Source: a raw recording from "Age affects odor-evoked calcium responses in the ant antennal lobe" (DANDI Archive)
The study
The authors image calcium in the antennal lobes of living clonal raider ants (Ooceraea biroi) given five general odorants, two alarm pheromones or paraffin oil solvent, and ask whether odour coding differs between young, nurse-like ants (about two weeks) and older, forager-like ants (about two months).

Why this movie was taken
It is one recording of many in that comparison, not selected for what it shows. A 20-day-old worker (clonal line B; ie1-DsRed, ObirOrco-QF2, 15xQUAS-GCaMP6s) receives 48% 4-methyl-3-heptanone, an alarm pheromone, triggered from 2.4 to 7.4 s. GCaMP6s reports calcium in Orco-positive olfactory sensory axons in the glomeruli. Two-photon imaging, right antennal lobe; up is lateral, right is anterior, though the picture may be rotated or mirrored. Top row: mean of 4 planes 25-70 µm deep; bottom row: mean of 4 planes 85-130 µm deep. Left: fluorescence. Right: dF/F against the first 3 volumes (dark grey none, brighter a rise, black a fall). 40 volumes, 1.21 s apart, 0 to 47.18 s; 0.385 µm per pixel. Only 8 of 33 planes are used, so some glomeruli are missed. Planes are aligned in x and y only; depth motion and bleaching are uncorrected and can cause lobe-wide mottling or dimming.

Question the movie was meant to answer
Does calcium in the antennal lobe change around the odour stimulus, and if so where, when and in which direction?

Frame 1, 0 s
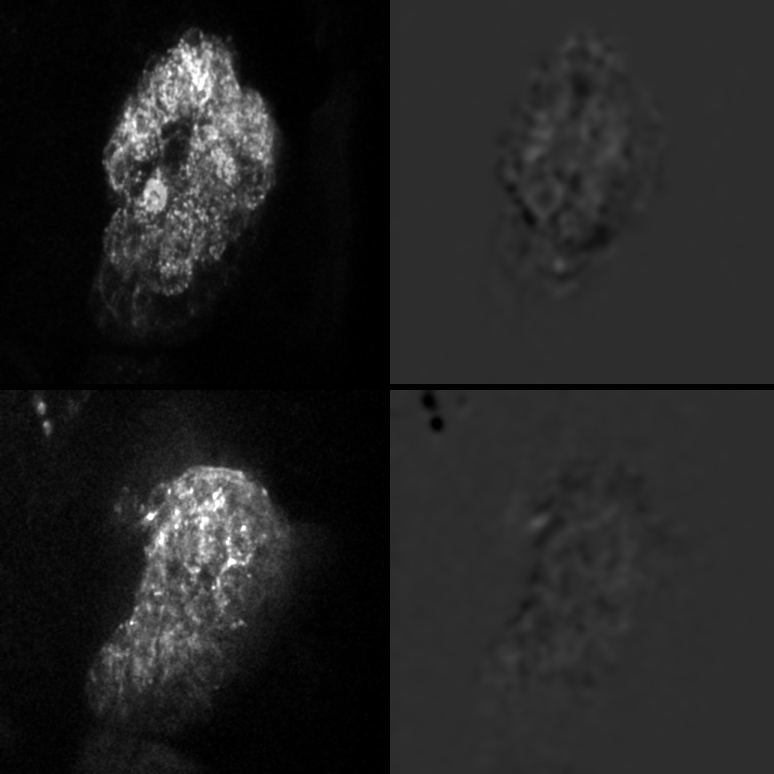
The antennal lobe is the ant's first olfactory relay. Sensory neurons in the antenna, each typically expressing one odorant receptor with the co-receptor Orco, send axons here, and axons sharing a receptor generally converge on one glomerulus, where they synapse with projection neurons and local interneurons. When odour opens the receptor-Orco channels, the neurons fire, calcium enters their terminals, and GCaMP6s there brightens. The test is which glomeruli the alarm pheromone 4-methyl-3-heptanone, triggered at 2.4 s, recruits, and whether any lose calcium. Clonal raider ants have about 500 glomeruli, so a selective code could involve only a few.

Before the odour, the axons are at rest. Resting GCaMP6s already outlines the packed, granular glomeruli in the shallower planes, including one conspicuously bright, ring-like glomerulus, probably reflecting dense terminals, high expression or high resting calcium. The dark central gap probably holds neuropil or tracts lacking Orco axons. Deeper down, streaks and bright strands suggest axon bundles among glomeruli. dF/F shows only faint mottling with paired light and dark edges, as small movements would produce; this volume is also part of its own baseline. The two black spots lie outside the lobe, so they are not a glomerular response.

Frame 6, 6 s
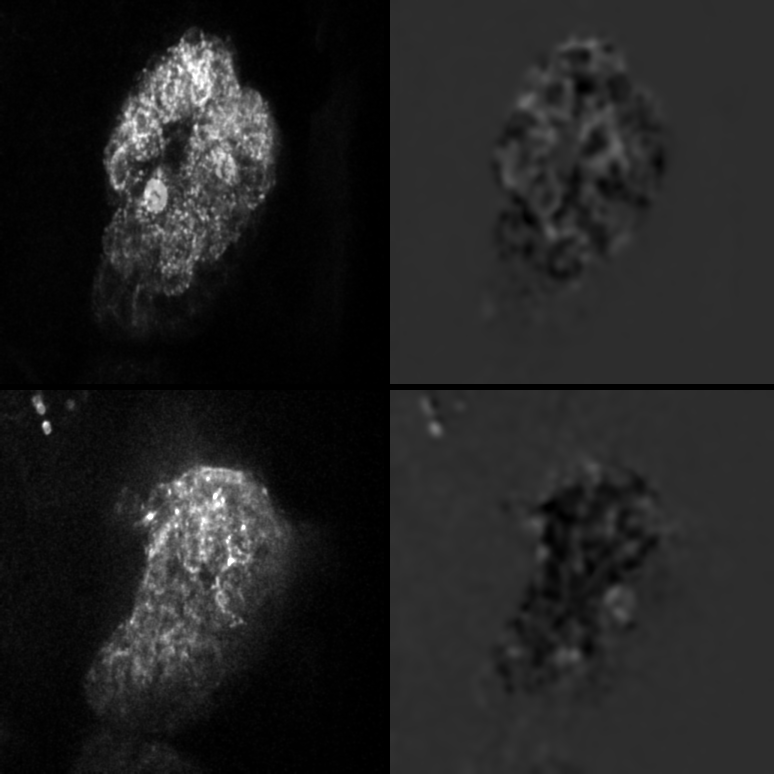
A few sensory axon populations may now be answering the pheromone. The best candidate is a compact, rounded, glomerulus-sized patch at one edge of the deeper lobe, beside the branched bright strand. It rises by about 6% at 5 s and 10% at 6 s, while odour is still being triggered. If real, receptor-Orco channels in one neuron class have opened, and spikes are driving calcium into their shared terminals; the lag from 2.4 s would include odour travel and GCaMP6s rise time. A smaller patch farther along the deep lobe appears in the same volume and is at first at least as bright, but it stops growing by 6 s while the candidate spreads to glomerular size, so it is the weaker case. Such sparseness fits earlier imaging in this species, where alarm pheromones activated few glomeruli.

Much of the remaining deep neuropil dims from 4 s, by about 8% at 6 s. GABAergic inhibition acts directly on sensory terminals in flies (PMC4994068) and could do this, but the shallow planes develop paired light and dark edges in the same volume, so depth movement is likelier. Bleaching alone would have begun with the first volume, and the lobe held steady until the trigger. Movement could also bring the patch into focus, so its later decay matters.

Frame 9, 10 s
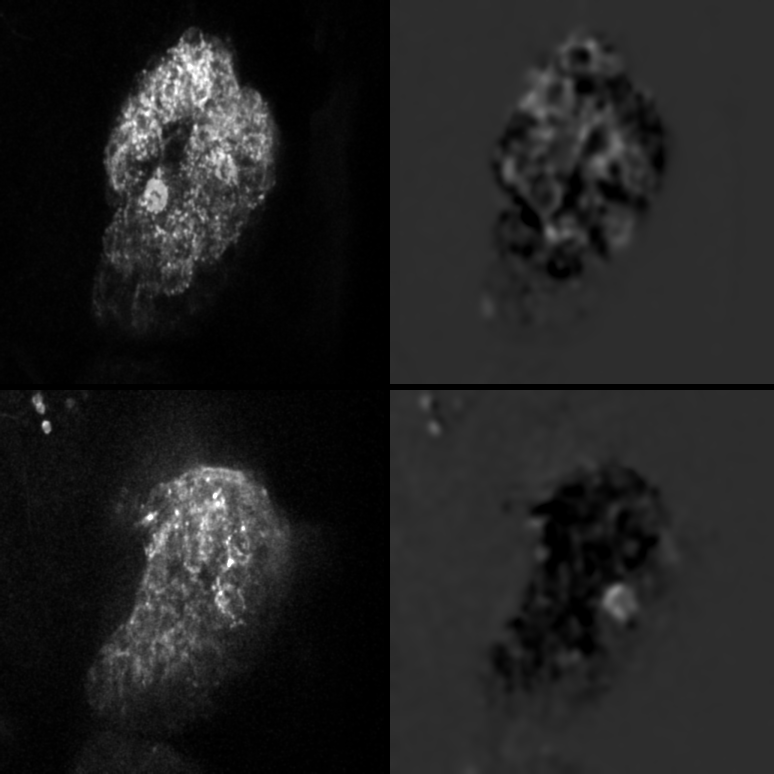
One sensory axon population is very probably responding to the pheromone. Calcium in the rounded patch beside the branched strand keeps building from 6 to 8 s, then stays about 25% above baseline at 10 s, over a region about 13 µm across, and its glomerular outline now stands out in the deep fluorescence itself. In a separate recording of this ant with the same pheromone, a glomerulus at the matching place also brightens from about 5 s, whereas with the related alcohol 4-methyl-3-heptanol that place does not rise. A focus shift would not readily reproduce that pattern, so a receptor tuned to the ketone is the simplest explanation. A very faint rise also emerges at the matching position in the shallower planes, probably the upper part of the same glomerulus or a neighbour.

The signal outlasts the trigger, which ended at 7.4 s. Lingering odour, continued firing of the receptor neurons and slow calcium clearance and GCaMP6s decay could all contribute.

The smaller rise noted earlier fades by 10 s and has no counterpart in the other recording, so it is a weak candidate. The surrounding deep neuropil has lost about 17% while shallow mottling strengthens, again suggesting depth drift, perhaps with bleaching, though lateral inhibition from GABAergic interneurons could add to it.

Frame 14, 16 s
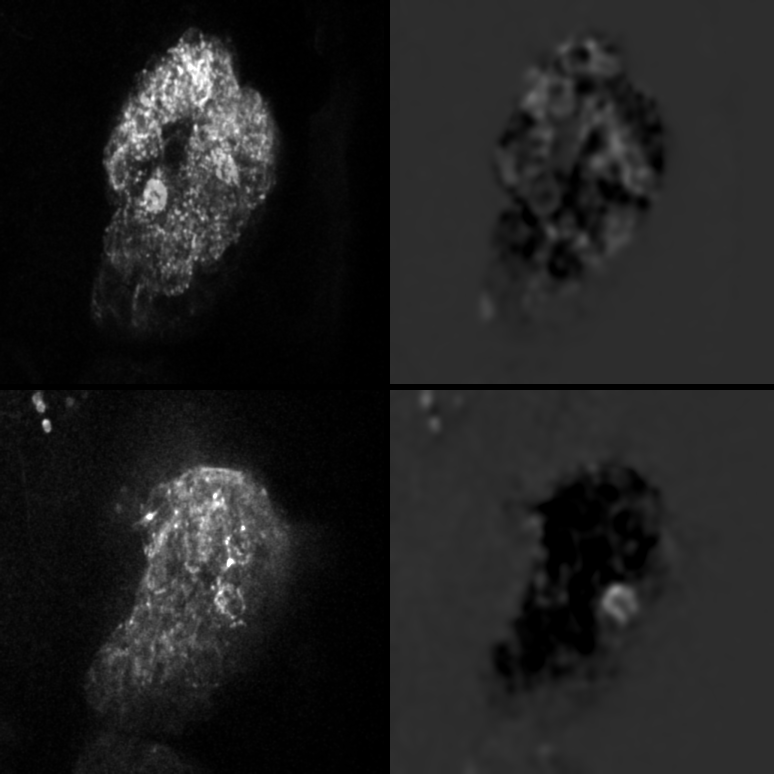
The sensory axons of the responding glomerulus keep their raised signal through 16 s, about 26% above baseline and nearly 9 s after the trigger ended, with no clear decay. The receptor neurons are probably still firing, driven by 48% pheromone lingering in the air or in the antennal sensilla, because GCaMP6s usually decays within a few seconds. In flies, strong odour pulses do leave receptor neurons firing after the pulse ends (PMC4994068). In a separate recording of this ant with the same pheromone, the signal has already begun to fall by about 15 s, so the length of the plateau is not fixed, and movement may help to hold it up here.

The signal is now stronger around the rim than in the core, and the deep fluorescence shows a matching ring. In honeybees, stained sensory axons branch mainly in the outer part of glomeruli (PMC4148592), which could explain this. A lasting depth shift could also reveal a different slice. The faint shallow counterpart persists.

The shallow mottling weakens at 13 s and returns at 15 s, too abruptly for bleaching, which points to movement. Deep neuropil stays dim and darkens slightly, so widespread inhibition remains unproven.

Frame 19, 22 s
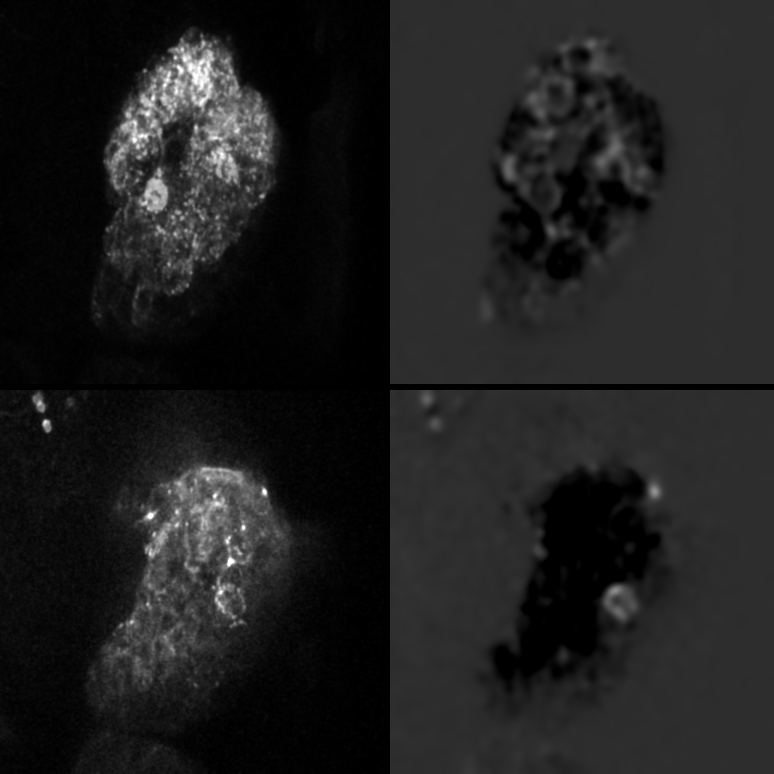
The sensory axons of the responding glomerulus still hold a raised signal at 22 s, almost 15 s after the trigger ended. The rise in the shell has weakened only slightly, to about 22%, while the core has fallen to about 11%, so the ring is now clearer in dF/F; a brief dip at 19 s interrupts it and then reverses. Pheromone retained in the antennal sensilla or nearby air could still be driving the receptor neurons. However, in a separate recording of this ant with the same pheromone the matching glomerulus is back near its starting level by 22 s, so the persistence here need not all be calcium. Its faint shallow counterpart also weakens after 18 s, just as shallow mottling sharpens, and a lasting change of depth could contribute to the plateau.

A new bright point at the far edge of the deep lobe from 21 s coincides with a tiny spot in the fluorescence. It is much smaller than the responding glomerulus, so it is more likely an axon strand or varicosity moving into focus than a newly recruited glomerulus. Deep neuropil darkens further, as drift plus bleaching would produce; inhibition remains unproven.

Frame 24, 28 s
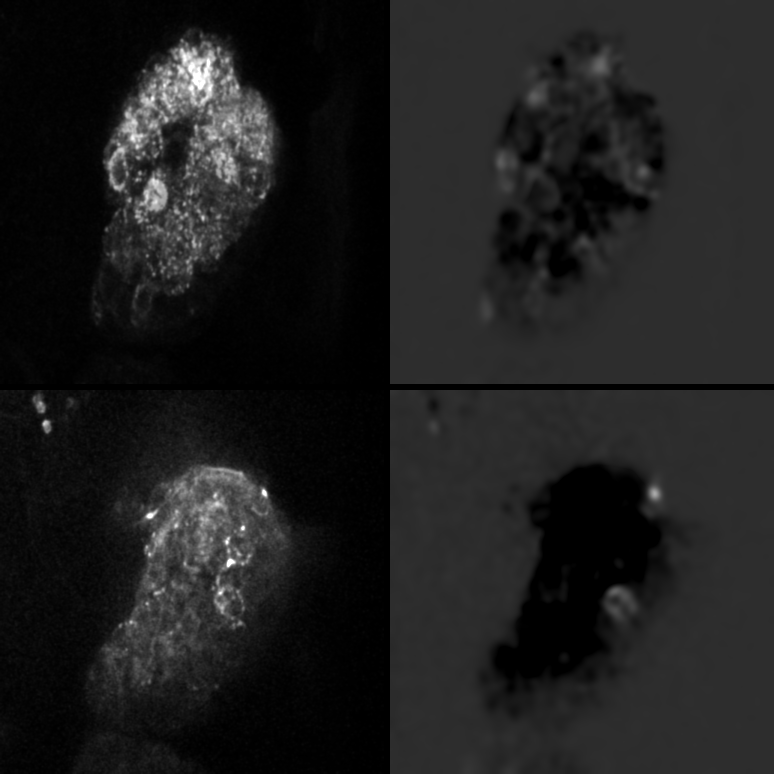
The sensory axons of the candidate glomerulus are probably losing calcium at last. Their raised signal weakens in small steps from about 24 s, and by 28 s the ring is fainter and incomplete, some 20 s after the trigger ended. A slow return would fit pheromone gradually leaving the antennal sensilla or nearby air, so that the receptor neurons fire less and their terminals clear calcium. Rise, plateau and partial decline make a response more plausible than one lasting focus shift. However, the deep neuropil around it darkens too, so bleaching or drift could account for part of the fall.

Movement certainly contributes at 28 s: the conspicuous shallow glomerulus looks more filled than ring-like, a neighbour at the lobe edge gains a sharper rim, and the shallow mottling rearranges within one volume. These look like different slices through resting axon terminals, not new recruitment. The bright point at the far deep edge persists without spreading to glomerulus size, still favouring a strand or varicosity.

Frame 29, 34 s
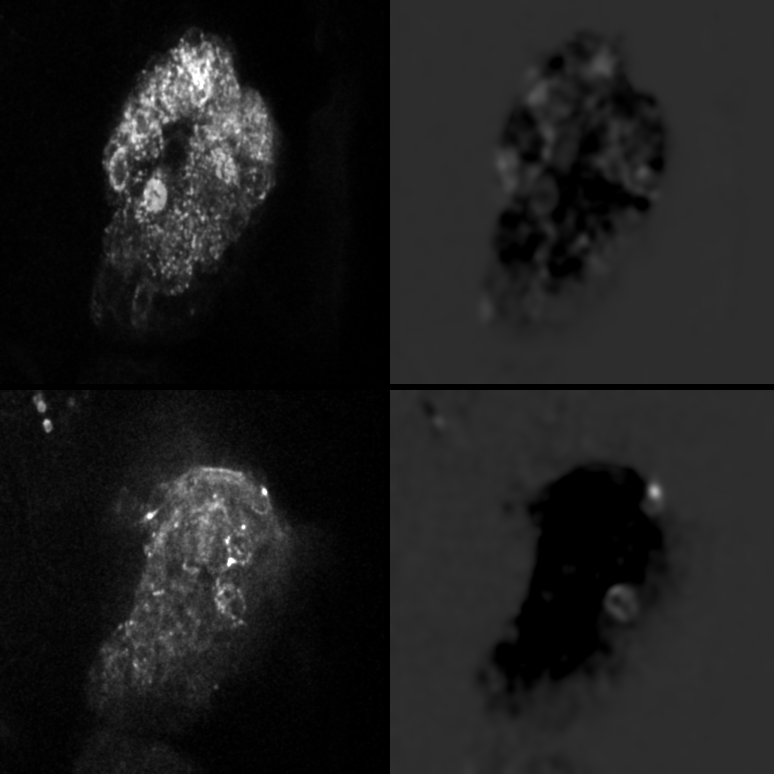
The sensory axons of the responding glomerulus are still slowly losing signal, and by 34 s, nearly 27 s after the trigger ended, the rise averages only about 2% over the whole glomerulus. This would fit pheromone leaving the antennal sensilla or nearby air so gradually that the receptor neurons fire a little less with each volume, since GCaMP6s decay alone would be much quicker. Bleaching could exaggerate the fall: the surrounding neuropil is about a third dimmer than at the start. The remaining rise is clearest in the part of the shell facing the branched strand, at about 13%, while much of the rest of the shell and the core are near or just below their starting level. Active terminals concentrated in the shell would give such a rim, but its unevenness also suits a slice that has changed.

No other axon population is convincingly recruited. A faint rim around the conspicuous shallow glomerulus strengthens and weakens between volumes, as small movements would cause. The bright deep-edge point persists beside a faint loop, so it may be a varicosity on another glomerulus's rim. Deep neuropil stays dim, leaving inhibition unresolved.

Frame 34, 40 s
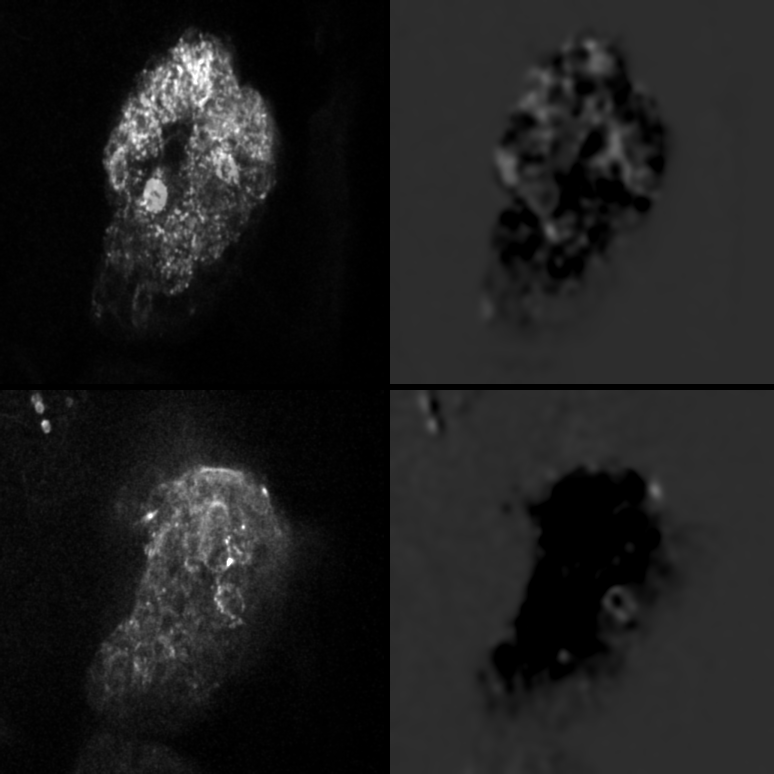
The sensory axons of the responding glomerulus are back near the fluorescence they started from, nearly 33 s after the trigger ended. The shell is close to its starting level, and the core drops about 11 to 16% below its own between 38 and 40 s. Declining receptor drive as pheromone clears would lower calcium throughout the terminals, but a core below baseline also needs bleaching, a changed slice or true suppression. The surrounding neuropil has meanwhile lost about 36%, so the glomerulus remains bright relative to its neighbours and its return to baseline no longer measures calcium cleanly.

Movement probably explains the last two volumes. Pale patches appear together beside the central gap and below the conspicuous shallow glomerulus, while the ring-shaped glomerulus at the lobe edge loses its crisp outline. Cells outside the lobe also gain paired light and dark edges. This looks like the tissue shifting, not late recruitment.

The deep-edge point fades along with its neighbouring loop, which favours a structure leaving focus over an odour response. Deep neuropil stays dim, still without clear evidence of inhibition.

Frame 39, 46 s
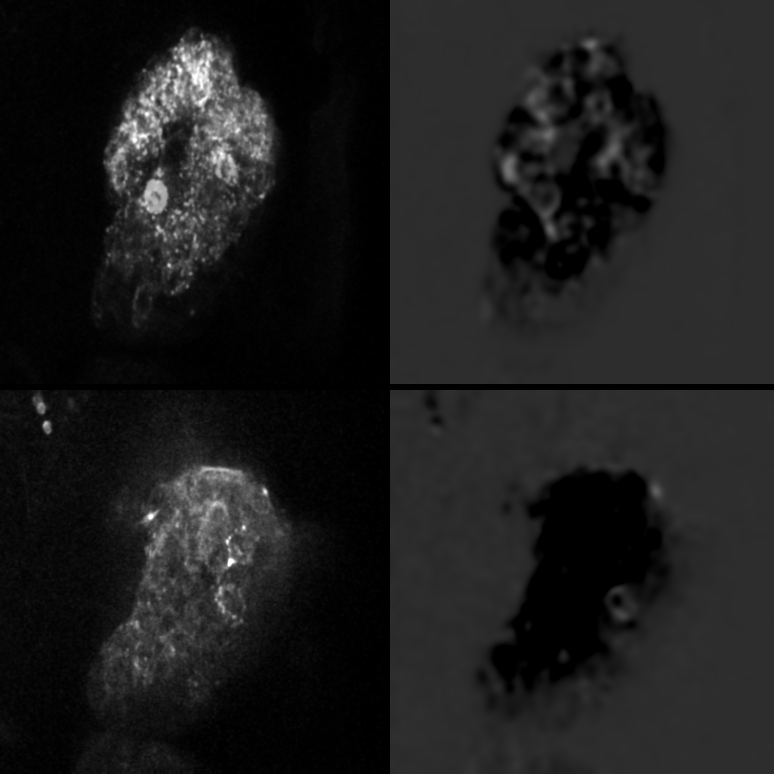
The sensory axons of the responding glomerulus are back near their starting fluorescence, nearly 39 s after the trigger ended. Their shell is now a faint, partly open ring around a core still below baseline. Receptor drive has probably waned, but whether it has ceased cannot be read here: the surrounding deep neuropil has lost almost 40%, so the glomerulus is still about one and a half times as bright relative to its neighbours as before the odour. In a separate recording of this ant with the same pheromone, that relative brightness has disappeared by this time, which suggests that part of what remains here is a changed slice.

No new axon population joins late. The pale patches around the central gap and below the conspicuous shallow glomerulus weaken from 41 to 45 s, then return together at 46 s, just as the ring-shaped glomerulus at the lobe edge again loses its outline. This repeat strongly supports tissue movement. The deep-edge point flickers rather than disappearing, so its earlier fading was not a lasting loss of focus.

Overall, the movie supports one very probable calcium rise, beginning at about 5 s. The widespread deep dimming never recovers, favouring drift and bleaching over transient inhibition. A solvent recording from a different, older ant shows no such glomerular rise and only about 10% dimming, but a solvent trial in this ant would be the fair control.

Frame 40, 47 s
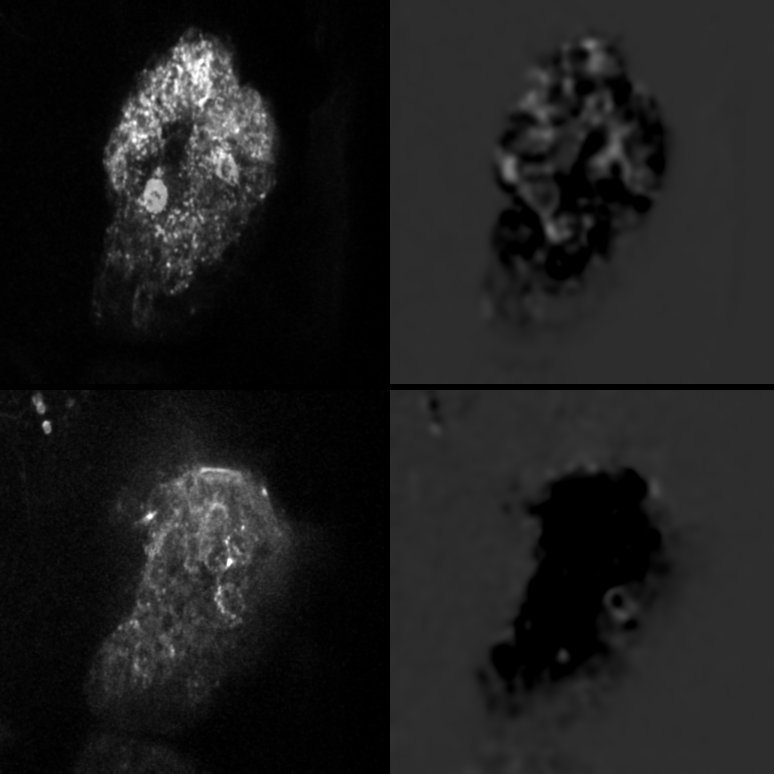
The sensory axons of the responding glomerulus change little in this last volume and end the movie close to their starting signal, about 40 s after the trigger ended. A faint shell remains around the dark core. The dark spot just outside the shell, on the side away from the branched strand, stands out more clearly, but it was already present and also showed in the 19 s movement episode, so it marks a displaced structure, not further loss of calcium in the terminals. The tissue moves at the same moment: the cells outside the lobe regain a light edge beside a dark one, the deep-edge point dims, and the ring-shaped glomerulus at the lobe edge stays blurred.

The pale shallow patches seen at 46 s persist and spread slightly, most clearly below the conspicuous glomerulus. They match the earlier movement episodes, so they probably are not late recruitment. Deep neuropil stays dim to the end, which leaves one very probable, slow calcium rise and no demonstrated inhibition.

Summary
Olfactory sensory neurons carry odour signals from the antenna to the antennal lobe, where axons sharing a receptor generally converge on one glomerulus. Receptor-Orco channels opened by odour make these neurons fire, and GCaMP6s reports the calcium entering their terminals. Before the trigger at 2.4 s, the axons show only resting fluorescence. One deep glomerulus beside the branched strand, about 13 µm across, begins to brighten at about 5 s, reaches about 25% above baseline by 8 s and remains there at 10 s, after the trigger ended at 7.4 s. Its signal stays raised to about 23 s, increasingly as a rim, then declines from about 24 s, reaching its starting level at about 34 s and leaving a faint shell at 47 s, with a core clearly below baseline from about 38 s. Deep neuropil holds steady for three volumes, dims from 4 s and loses almost 40% without recovering. Its texture changes as the dimming starts, which suggests that the imaged slice has shifted, probably along with bleaching. Shallow changes come and go together, as movement would produce.

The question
The movie answers this partly. Calcium very probably rises in sensory axons of one deep glomerulus, beginning at about 5 s, clear at 8 to 10 s and fading from about 24 s. A separate recording of this ant with the same pheromone shows the matching glomerulus brightening at the same time, and one with 4-methyl-3-heptanol does not, which is the best evidence that this is a response to the odour. The very faint shallow rise above it adds little. No other glomerulus is convincingly recruited; a smaller deep patch at 5 to 7 s fades by 10 s and does not recur in the other recording. No calcium decrease is demonstrated: the deep dimming is lasting and confounded by drift and bleaching, which also make the late return to baseline unreliable, because the glomerulus stays bright relative to its neighbours. A solvent recording from a different, older ant shows no such rise, but this ant's own solvent trial was not examined. With only 8 of 33 planes, neither the full response pattern nor any age difference can be judged.

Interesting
1. The responding axons keep a raised signal for over 15 s after the trigger, whereas in the other recording of this ant with this pheromone the signal is back near its start by about 22 s. Pheromone may linger in the air or sensilla, the receptor neurons may keep firing, as fly neurons do after strong pulses (PMC4994068), or a depth shift may prolong the apparent rise. I am confident that the signal outlasts the trigger in both recordings, but unsure of the cause and true length. Measuring odour with a photoionisation detector, recording from sensilla and lowering the dose would separate these.

2. The signal becomes strongest at the glomerular rim. Active terminals may lie mainly in an outer shell, as stained sensory axons do in honeybees (PMC4148592), or drift may have exposed another slice. Confidence is low to moderate. Imaging every plane with a calcium-independent axonal marker, then staining synapses, would test this.

3. One shallow glomerulus is unusually bright at rest, about 1.6 times the lobe average, yet shows no convincing response. Its axons may be dense, express more GCaMP6s or have high resting calcium. The brightness is certain, its cause unknown. Anti-GFP staining with an axonal counterstain, ratiometric calcium imaging and a wider odour panel would help.

